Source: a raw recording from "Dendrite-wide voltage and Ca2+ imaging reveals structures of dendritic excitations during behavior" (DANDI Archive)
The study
The authors image voltage and calcium simultaneously across the dendrites of neurons in mouse hippocampal CA2 during behaviour, to ask how electrical excitations and calcium signals are organised over the dendritic tree. An AAV delivers Voltron2 (voltage, loaded with JF608 dye) and GCaMP8m (calcium). An implanted prism gives a side view of the dendrites.

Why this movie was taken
It is one recording of a collection from several mice, not chosen for its content, and may be uneventful. Mouse C013 is a 107-day-old C57BL/6J male. Only the GCaMP8m channel (brighter as calcium rises) is shown, from a spinning-disk one-photon microscope; the 1 kHz voltage channel is not. Top: fluorescence. Bottom: dF/F of the same field against each pixel's 30th percentile in the clip, from -1% (black) to +19% (white). The clip has 200 frames over 57.52 s, about 0.29 s apart, each averaging 12 raw frames (about 41.5 Hz), so faster events are blurred. Rigid motion was corrected; residual motion can briefly outline edges and specks. Scale and orientation are unknown, and there are no usable behaviour or reward times.

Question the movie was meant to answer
Does calcium change in the labelled dendrites during this stretch of behaviour and, if so, when, where and over what extent?

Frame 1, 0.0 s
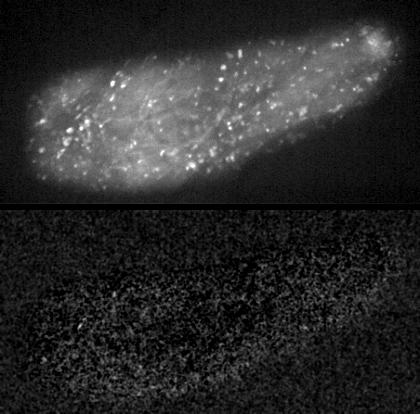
The dendrites of CA2 pyramidal neurons are close to their calcium baseline as the recording opens. In dF/F the tissue shows only fine noise a few percent deep, with no branch or connected stretch of dendrite standing out. A few isolated specks, mostly on bright puncta, are slightly raised; they may be small local calcium signals, but residual motion at sharp edges could produce the same thing.

The field seen through the prism holds thin, faint processes crossing a hazy background, probably out-of-focus labelled dendrites and neuropil, along with many compact bright spots. These spots are probably dendrites seen end-on, varicosities or indicator-rich aggregates; their steady brightness alone does not mean high calcium. A broader bright patch at the narrow tip probably holds cell bodies, quiet for now.

In pyramidal neurons generally, synaptic input depolarises the dendrites and somatic spikes travel back into them. Calcium enters through NMDA receptors and voltage-gated channels, most strongly during bursts or dendritic spikes, and is then buffered and pumped out. GCaMP8m brightens as it binds that calcium, so it reports the consequence of excitation rather than voltage itself. The movie asks whether such entry occurs here, and whether it stays in one spot, fills a branch or spreads across many dendrites together.

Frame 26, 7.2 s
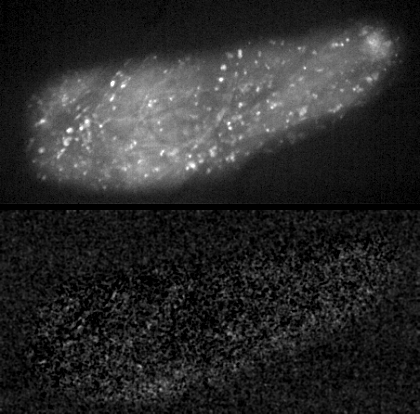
The CA2 dendrites stay near their calcium baseline for these seven seconds: no branch brightens along its length, and no large calcium transient appears in the sampled frames. The hazy, wider part of the field lifts by at most a few percent around 2.3 s and is back down by 3.5 s. Similarly faint patches then appear at its margins, including the lower edge at 7.2 s, with no consistent order or spread.

If these patches are calcium, they probably sum weak activity in many out-of-focus dendrites, which one-photon light blurs together. Blood-volume changes or slight focus shifts could produce the same diffuse drift, so I would not call them dendritic events. The raised specks from the opening keep returning beside the same bright puncta as thin slanted streaks, which now favours residual motion over local calcium entry. Subthreshold voltage changes or isolated spikes could still be occurring without admitting enough calcium to show here.

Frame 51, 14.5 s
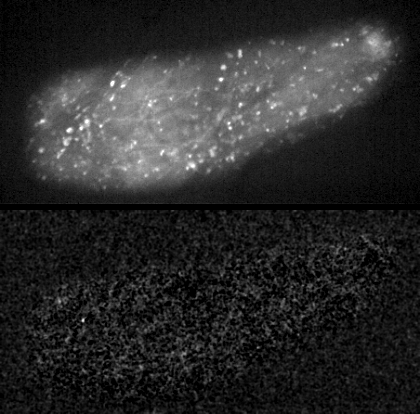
A single CA2 dendrite fills with calcium along a continuous stretch at 14.2 s, the first convincing dendritic event here. It is in noise at 13.9 s, rises about 8% along a thin process in the wider part of the field, with a weaker extension toward the narrow tip, and is back near noise by 14.5 s. Filling a whole stretch this fast fits voltage-gated entry during a brief burst or dendritic spike. The probable cell bodies at the tip stay at baseline, so either an unseen soma fired or the dendrite spiked on its own. In slices, CA2 dendrites do fire local sodium spikes (PMC4270080).

Elsewhere the dendrites stay near baseline. The faint lift along the lower tissue margin gives way by 11.0 s to a lift along the opposite margin, which favours tissue displacement over shared activity. Faint streaks near the lower margin at 12.1 and 12.7 s follow that displacement and remain ambiguous.

One tiny spot beside the bright puncta at the blunt end is faint at 8.4 s and still raised at 14.5 s. It lies on a bright punctum that gains light there while losing it on the opposite flank. A small movement of that punctum explains this better than calcium held for six seconds.

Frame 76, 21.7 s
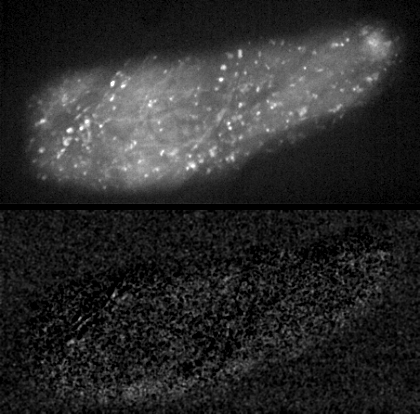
The CA2 dendrites are quiet again, and no branch or group of dendrites shows a convincing calcium transient after the one at 14.2 s. A diffuse rise of a few percent in the wider part of the field at 15.6 s is gone by 16.8 s, so it remains ambiguous between weak summed activity and a focus shift.

The tiny spot beside the bright puncta fades from 14.5 s, stays faintly visible to about 20.5 s and is lost in noise at 21.7 s. As it fades, the punctum's opposite flank regains its light, so the punctum has probably drifted back rather than cleared calcium slowly.

By 21.7 s the tissue has probably shifted: paired bright and dark slanted streaks flank the puncta, the upper margin darkens and the lower margin lifts together. Displacement explains all three better than dendritic calcium entry, even though the streaks resemble active branches.

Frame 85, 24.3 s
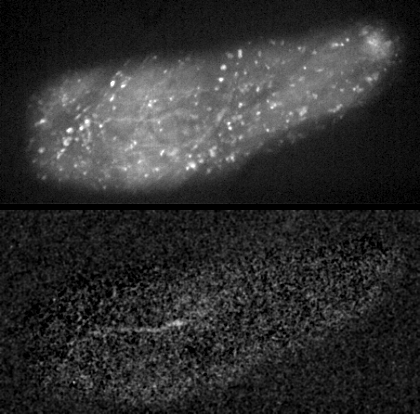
A second CA2 dendrite takes up calcium along a continuous stretch, on a different course from the one active at 14.2 s. At 24.0 s this process is indistinguishable from noise. By 24.3 s it has risen about 7% and stands out as a thin line across the wider part of the field, brightest at the end nearer mid-field and fading toward the bright puncta. The same faint process also brightens in raw fluorescence, without the dark partner line that marked the earlier displacement, which has mostly subsided by 23.4 s.

Such rapid filling of a whole stretch fits voltage-gated calcium entry during a back-propagating burst or a dendritic spike better than input to one spine. Neighbouring in-focus processes and the probable cell bodies at the tip stay near baseline, so probably one cell or branch is active, with its soma silent or out of view. The haze beyond the brighter end lifts slightly, perhaps from its out-of-focus continuation. The frames are too slow to show where the excitation began, and out-of-focus background probably dilutes the measured dF/F.

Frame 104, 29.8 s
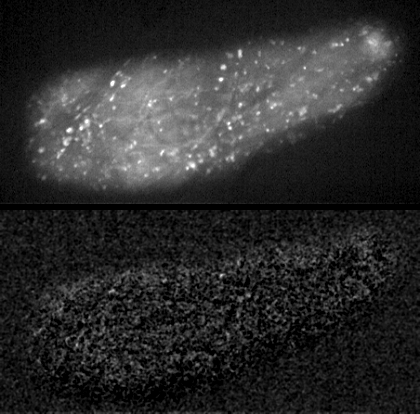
The active CA2 dendrite has cleared its calcium: the line that stood out at 24.3 s is already down to about 1% by 24.6 s along its whole length, and its process is faint again in raw fluorescence. A rise and fall within about 0.6 s fits brief calcium entry, such as one short burst or dendritic spike, followed by buffering and extrusion and by GCaMP8m's fairly fast release of calcium. Prolonged or repeated excitation would probably have left a visible tail. The sampling is too coarse to give a decay time or to show whether one end cleared first.

No other branch convincingly joins in afterward. A short, faint streak near the upper margin at 25.1 s appears in only one sampled frame, so it could be weak activity or noise. By 29.8 s the upper margin lifts while the lower darkens, the reverse of 21.7 s, so tissue displacement is more likely than shared dendritic calcium entry.

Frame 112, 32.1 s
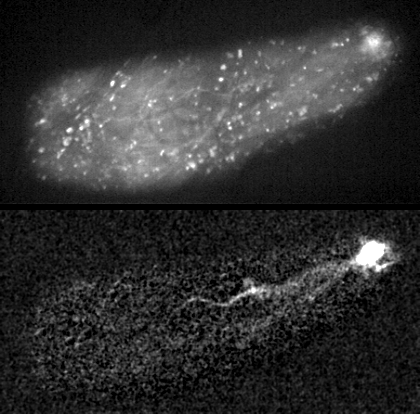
A CA2 neuron fills with calcium from its cell body at the narrow tip into its dendrites, the strongest and most extensive event so far. The soma is at baseline at 31.8 s; by 32.1 s its raw fluorescence is up by more than half. A short process beside it, probably another dendrite, lights up too. Two hazy bands leave the soma toward mid-field, and the upper one sharpens into a thin, sinuous dendrite, brightest beside a small side structure. The bands are probably branches at different depths: in CA2 a single apical dendrite soon splits into several long branches (PMC4270080).

Joint filling of soma and dendrites favours a somatic burst whose spikes invade the dendrites over an isolated dendritic event. However, both appear in the same frame, so the starting point is unresolved. The dimmer dendrites could hold less calcium or simply be diluted by background.

Earlier, at 30.6 s, a different dendrite running inward from the upper margin brightens alone by about 8% and is gone by 30.9 s. The soma at the tip does not rise with it, so a local dendritic spike and back-propagation from an unseen soma both remain possible.

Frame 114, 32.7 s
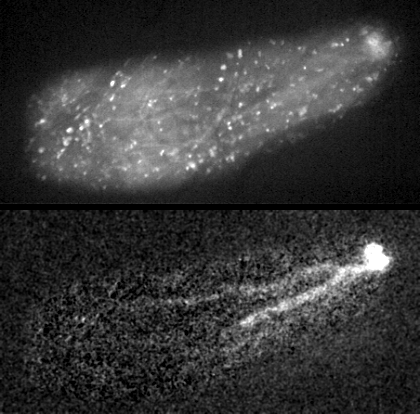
Firing passes from one CA2 neuron to a neighbour packed beside it at the narrow tip, so two overlapping cells burst within about half a second. The first soma, up by more than half at 32.1 and 32.4 s, falls to about 20% at 32.7 s. The second soma, beside its dendritic side, rises from under 10% to about 30% in the same step. A thicker straight dendrite fills with it toward mid-field, with a fainter band alongside, and these probably belong to this second cell. The steady bright puncta argue against tissue displacement.

The first cell's sinuous dendrite is fading by 32.4 s and nearly lost at 32.7 s, so that cell has probably paused while its neighbour fires. Shared input, perhaps a network burst, could recruit them in close succession, or the timing could be chance.

At 32.4 s a separate thin dendrite lights up deeper in the field and is gone one step later. It follows the course that filled alone at 14.2 s, when neither soma rose. It may be a branch of the first neuron able to spike on its own, or part of a third cell.

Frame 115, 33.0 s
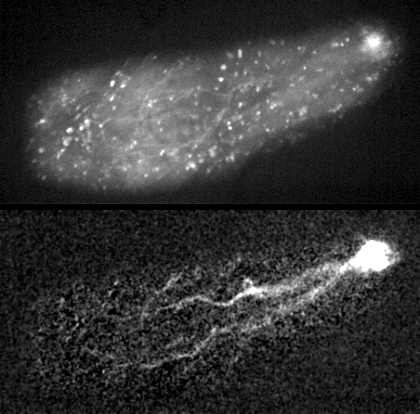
The first neuron bursts again, harder, and drives calcium far into its dendrites, in the most extensive filling so far. Its soma jumps from about 20% to about 80% above baseline. The upper sinuous dendrite that filled at 32.1 s refills along the same course, brightest again beside its small side structure, and now carries signal into a distal continuation that stayed dark then. A lower dendrite fills as well, on a far course distinct from the thin dendrite of 32.4 s. Part of the dendrite that lit alone at 30.6 s also brightens, more weakly.

Strong somatic bursting with deeper back-propagation fits best, although dendritic spikes could be adding calcium. Spikes need not enter every branch equally: in cortical pyramidal cells, back-propagating spikes load some branches and not their sisters (PMC8979587). The hotspot may also reflect where the dendrite comes into focus.

The second neuron is probably already clearing. Its straight dendrite no longer stands out from the lower hazy band beside it. The saturated area at the tip has widened because both somata hold calcium and the first scatters light.

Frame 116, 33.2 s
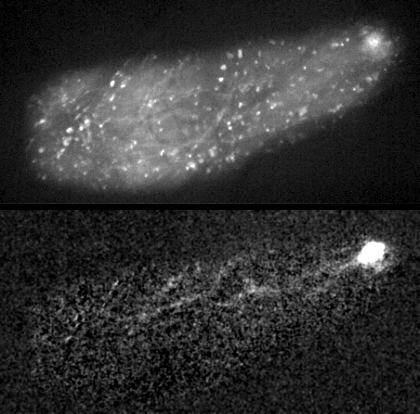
Calcium leaves the dendrites nearer the soma while the farther ones hold on, so the tree does not empty uniformly. Within one sampled step the lower branch drops into noise, and the upper dendrite loses more than half its signal around the hotspot. Its distal continuation, however, is as bright as before, and so is the dendrite that lit alone at 30.6 s, now the arc beyond the hotspot.

Thin dendrites generally clear calcium faster than somata because they have more membrane per volume. Persistence far out therefore suggests later or renewed entry there, perhaps local dendritic spikes. Those stretches could also belong to another cell, and slower local clearance cannot be excluded.

The soma falls from about 80% to about 46% above baseline, though it still exceeds the dF/F display range. It has lost a fraction similar to the proximal dendrite's, so the apparent lag of the soma here comes mainly from the clipped display. Its shrinking edge probably reflects less scattered light and the neighbouring soma clearing.

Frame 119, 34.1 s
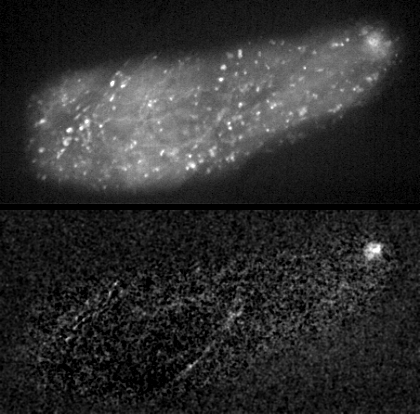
The neuron at the narrow tip keeps firing until about 33.8 s and then stops. Its soma holds near 45% above baseline at 33.2 and 33.5 s and 39% at 33.8 s, then drops to 12% at 34.1 s. Left alone, its calcium falls to about a third in one step, so the plateau needs continued entry. At 33.5 s the upper sinuous dendrite refills beside its side structure with no matching jump in the soma, as a brief burst within ongoing firing, or added dendritic entry, could produce.

Lower dendrites brighten too, but not simply as the pair seen at 33.0 s: the signal includes stretches that were active then and at 32.4 s. One neuron with several lower branches, entered differently from burst to burst, is the simplest reading, though two cells sharing input could do the same. By 33.8 s all have largely faded, and by 34.1 s the soma is a small dim patch.

A line running obliquely from mid-field toward the lower margin is faint at 33.8 s and clearer at 34.1 s. It marks a process that has stood out weakly before with no cell firing, and paired streaks show displaced tissue. I would not count it as an active dendrite.

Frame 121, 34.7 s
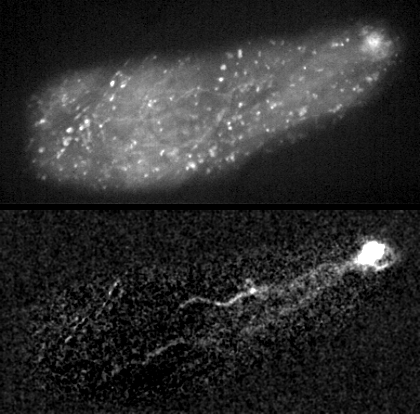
The neuron at the narrow tip fires another strong burst after a pause. Its soma has nearly cleared at 34.4 s, about 7% above baseline, and by 34.7 s it is up by nearly half. The upper sinuous dendrite, with the same hotspot and side structure, refills with it, as in each strong burst of this cell so far. Its far continuation, bright at 33.0 s, does not fill this time.

A lower dendrite fills too, but its distal course differs again from those active at 32.4 and 33.0 s. The hazy bands near the soma converge as before, so these are probably different daughter branches of one neuron, entered by some bursts and not others. Local synaptic input, dendritic spikes or variable back-propagation could make that choice; slight changes in focus could exaggerate it, and another cell's branches could be mixed in.

The short process on the soma's far side lights up again, as it did with this soma at 32.1 and 33.0 s. It is probably a basal dendrite filled by the same spikes. The oblique line fades to background as the soma fires, so it still gives no evidence of a second active cell.

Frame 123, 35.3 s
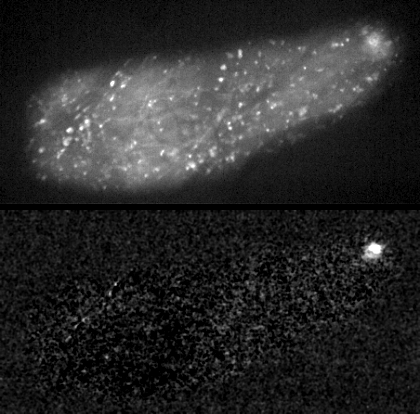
The neuron at the narrow tip goes on firing to about 35.0 s, but its dendrites take in less calcium before the soma quiets. At 35.0 s the soma is as loaded as at 34.7 s, nearly half above baseline. Over the same step the upper dendrite loses about half its signal, leaving a beaded trace near its former hotspot, and the lower dendrite is almost lost. By 35.3 s the dendrites are in noise and the soma is down to about 15%, a small core with a dimmer lobe on its dendritic side.

Since the soma did not decline, this is more than fast clearance in thin processes. Later spikes probably invaded the dendrites less well, or an initial dendritic boost was missing. Activity-dependent weakening of back-propagating spikes is known in pyramidal cells (PMC13050696). The final fall in the soma then marks the end, or near end, of firing.

The short far-side process fades with the dendrites by 35.0 s, as expected of a thin basal dendrite. The streaks beside the distant puncta still look like tissue displacement.

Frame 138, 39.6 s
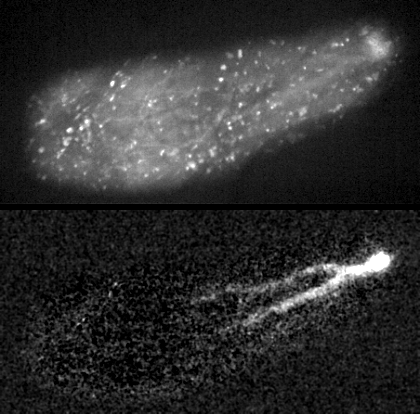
A CA2 neuron at the narrow tip fills with calcium through its soma, a thick proximal dendrite and two daughter branches, the clearest soma-to-dendrite continuity so far. Nothing stands out there at 39.3 s; by 39.6 s the soma is up by about half and the trunk by about a quarter, and both branches fade toward mid-field. A short trunk dividing early into long branches is typical of CA2 pyramidal cells (PMC4270080). A strong burst back-propagating through the tree is the likeliest cause, though the start falls between sampled frames. The fading could reflect weaker invasion, thinner branches or a change in depth.

This is the second neuron, the one that fired at 32.7 s. Its soma and straight dendrite lie in the same places as then, and the fainter band seen beside the straight dendrite is its other branch. The first neuron's soma next to it stays near baseline.

That first cell was not finished at 35.3 s: it is nearly clear at 35.8 s, rises again by about 17% at 36.7 s, and is close to baseline by 37.6 s. No dendrite clearly joins it, but after so weak a burst any dendritic signal would be near the noise.

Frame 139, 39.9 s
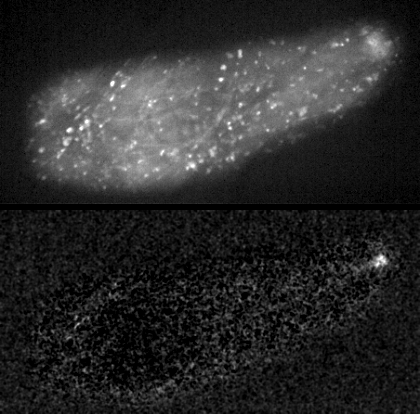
The CA2 neuron has stopped bursting, and its whole dendritic tree has cleared calcium within one sampled step. Both daughter branches are lost in noise. The thick proximal dendrite, about 26% above baseline at 39.6 s, keeps only about 2%. The soma has shrunk to a small, patchy core, down from about 48% to 10%. The distant puncta stay sharp and in place, so loss of focus is an unlikely cause.

So large a fall in about 0.3 s fits a brief burst, with calcium quickly buffered and extruded and GCaMP8m releasing it within a few hundred milliseconds. Continued strong firing would have kept the trunk loaded.

Raw fluorescence is not clipped like the dF/F display, and it shows the soma keeping about a fifth of its signal where the trunk keeps less than a tenth. Clearance is therefore somewhat faster in the dendrite, as its greater membrane per volume predicts, but the soma lags by only a fraction of a second. No other dendrite takes over, so this burst recruits no visible neighbour.

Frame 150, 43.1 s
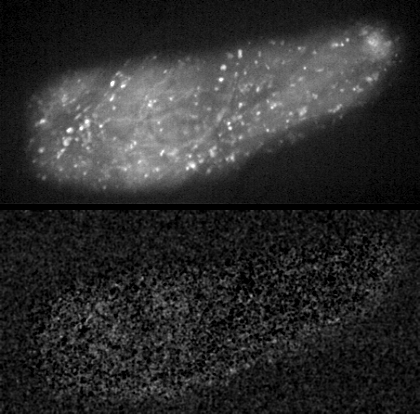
The CA2 neurons at the narrow tip have fallen quiet. The soma still loaded at 39.9 s is down to at most a weak haze by 40.5 s, and no soma or dendrite convincingly refills in the sampled frames through 43.1 s. Somatic calcium therefore outlasted the dendritic signal by well under a second, which argues against continued strong firing or seriously impaired clearance. Sparse spikes could still go undetected.

The slower change lies in the out-of-focus tissue of the wider part. Its haze sits near or below baseline until about 41.0 s, then recovers unevenly to a lift of a few percent by 43.1 s, without resolving into branches. Returning weak activity across many blurred dendrites and axons could do this, but so could blood volume falling and absorbing less light, or a focus shift. The lower margin brightens and fades meanwhile, and streaks recur beside the puncta, so displacement probably contributes. I would not count this as a dendritic event.

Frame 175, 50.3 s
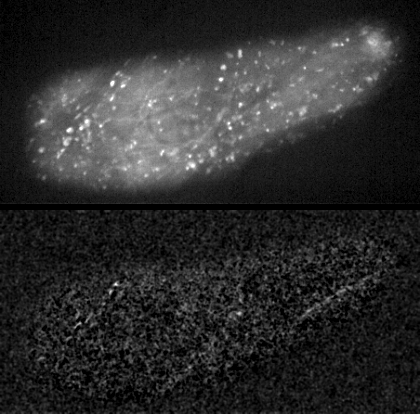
A CA2 dendrite probably takes up a little calcium at 50.3 s, as a faint line running from near the narrow tip toward mid-field, just inside the tissue margin. Only a spot at its tip end shows at 50.0 s. Its length and continuity would fit voltage-gated entry along a whole stretch, but the signal is a few percent, close to the noise. A weaker line lay along the same course at 12.7 s, and the tissue has shifted again, as streaks beside the distant puncta show. Neither soma at the tip rises with it, so any event would be a local dendritic spike or spikes from an out-of-focus soma.

A clearer change comes earlier. At 43.6 s a short patch at the upper margin beside the distant puncta brightens by about 8%, and roughly half remains at 43.9 s. This rise and decay, with little displacement at that moment, suggests calcium entry in a stretch of dendrite or a small process at the edge of the view. It is too short to assign to a cell.

The diffuse lift in the wider part peaks near 44.2 s, is patchier by 45.4 s and has largely gone by 46.8 s, never resolving into branches. It remains ambiguous between weak summed activity, blood volume and focus.

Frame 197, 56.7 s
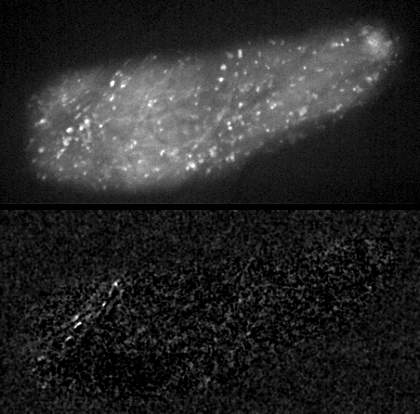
The first neuron at the narrow tip fires one more strong burst and carries calcium into its dendrites, then clears. Its soma is at baseline at 54.3 s; by 54.6 s it is up by about 40%, while two dendritic bands diverge from it toward mid-field. The upper one sharpens at the same hotspot, and the short process on the soma's far side lights up. Both features match the cell that fired repeatedly until 36.7 s, with back-propagation the likeliest route. Only about 5% is left in the soma at 54.9 s, so the burst was brief. The second neuron stays near baseline.

At 53.2 s a compact patch near the blunt upper corner brightens by more than 10%, fading through 53.5 s. The same corner lifts weakly whenever that margin shifts, so displacement contributes, but this rise is about twice as large as any other there. A brief calcium signal in an out-of-focus process is possible.

The line seen at 50.3 s is gone by 51.5 s. The oblique line near the lower margin at 52.3 and 53.5 s is the process seen at 34.1 s; its repeated appearance without any active soma favours motion or focus. By 56.7 s no branch is active.

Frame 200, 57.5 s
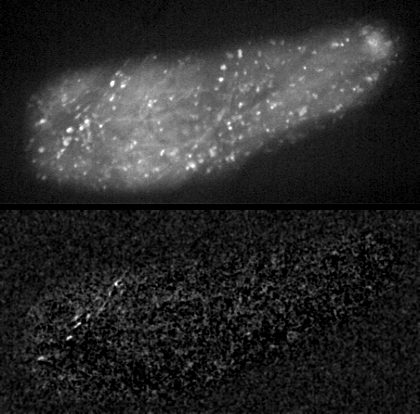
The second neuron at the narrow tip shows one last, weak calcium rise as the recording ends, probably from a few spikes or a short burst. It is at baseline at 56.9 s, rises by about 7% at 57.2 s and is lost in noise by 57.5 s. The patch is centred on the soma that fired at 39.6 s, while the first neuron beside it does not change. No dendrite clearly fills; calcium entry there may have been too small to see, although the surrounding haze lifts slightly.

A faint oblique streak near the lower margin at 56.9 and 57.2 s, like the steady streaks beside the distant puncta, could be displacement.

Over the whole clip, convincing calcium entry is sparse and brief. It ranges from single dendritic stretches, the first at 14.2 s, to somatic bursts of two neighbouring neurons filling several branches, concentrated between 30.6 and 39.6 s. Each dendritic filling faded within about a second, and shared activity across the field was never convincing.

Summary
CA2 pyramidal neurons admit calcium into their dendrites when spikes, particularly bursts, or dendritic spikes open voltage-gated channels; buffers and pumps then remove it, and GCaMP8m tracks the result. Here single dendritic stretches filled by about 7–8% and cleared within about 0.6 s at 14.2, 24.3 and 30.6 s, with the cell bodies at the narrow tip at baseline. From 32.1 s two neighbouring somata took part. The first fired at 32.1–32.4, 33.0–33.8 and 34.7–35.0 s, weakly at 36.7 s, and again at 54.6 s. In the strong bursts it filled the same upper sinuous dendrite, with varying lower and distal branches. The second fired at 32.7 s, as the first paused, at 39.6 s through its soma, trunk and two branches, and weakly at 57.2 s. At 33.2 s calcium fell near the soma but held in the far dendrites; at 39.9 s only a somatic core remained. Brief patches at the tissue edge at 43.6 and 53.2 s and a faint line at 50.3 s are less certain. The field was quiet at 57.5 s.

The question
Yes, dendritic calcium changes, and the movie answers when and where clearly but extent only partly. Single stretches fill at 14.2, 24.3 and 30.6 s, and possibly at 50.3 s. Larger events, joining somata at the narrow tip to dendrites reaching mid-field or beyond, occur at 32.1–35.0, 39.6 and 54.6 s. The frames at 0.0, 29.8 and 57.5 s show the quiet state; that at 39.9 s shows an event ending. No convincing rise covered all labelled dendrites. Out-of-focus branches, overlapping cells and a clipped display hide each tree's full extent. Sampling at 0.29 s cannot show whether excitation began in soma or dendrite, and without behaviour times no cause can be assigned.

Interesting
1. Bursts of one neuron seem to fill different branches. The upper dendrite filled at 32.1, 33.0, 33.5 and 34.7 s, but its far continuation was clearly bright only at 33.0 and 33.2 s, and the lower dendrite took different courses at 32.4, 33.0 and 34.7 s. The course of 32.4 s had also filled alone at 14.2 s. Variable back-propagation or local spikes could do this, as could a second cell or small focus changes. The differing courses are fairly certain, their ownership is not. Image the tree in three dimensions and compare branch voltage with calcium.

2. Soma and dendrites can part company. At 35.0 s the soma was as loaded as at 34.7 s while its upper dendrite had lost half its signal, suggesting weaker invasion late in the burst. At 39.9 s the trunk had lost over 90% and the soma about 80%, fitting faster dendritic clearance. Confidence is moderate, from single steps. Use the voltage channel and the full frame rate.

3. Neighbouring neurons fired in turn. The first cell fell from more than half above baseline to about 20% at 32.7 s just as the second rose, then burst again at 33.0 s. Shared input with local inhibition, perhaps during a network event such as a sharp-wave ripple, could order them, or it could be chance. Confidence is low, with one such exchange. Record local field potential and behaviour, and test timing against shuffled data.

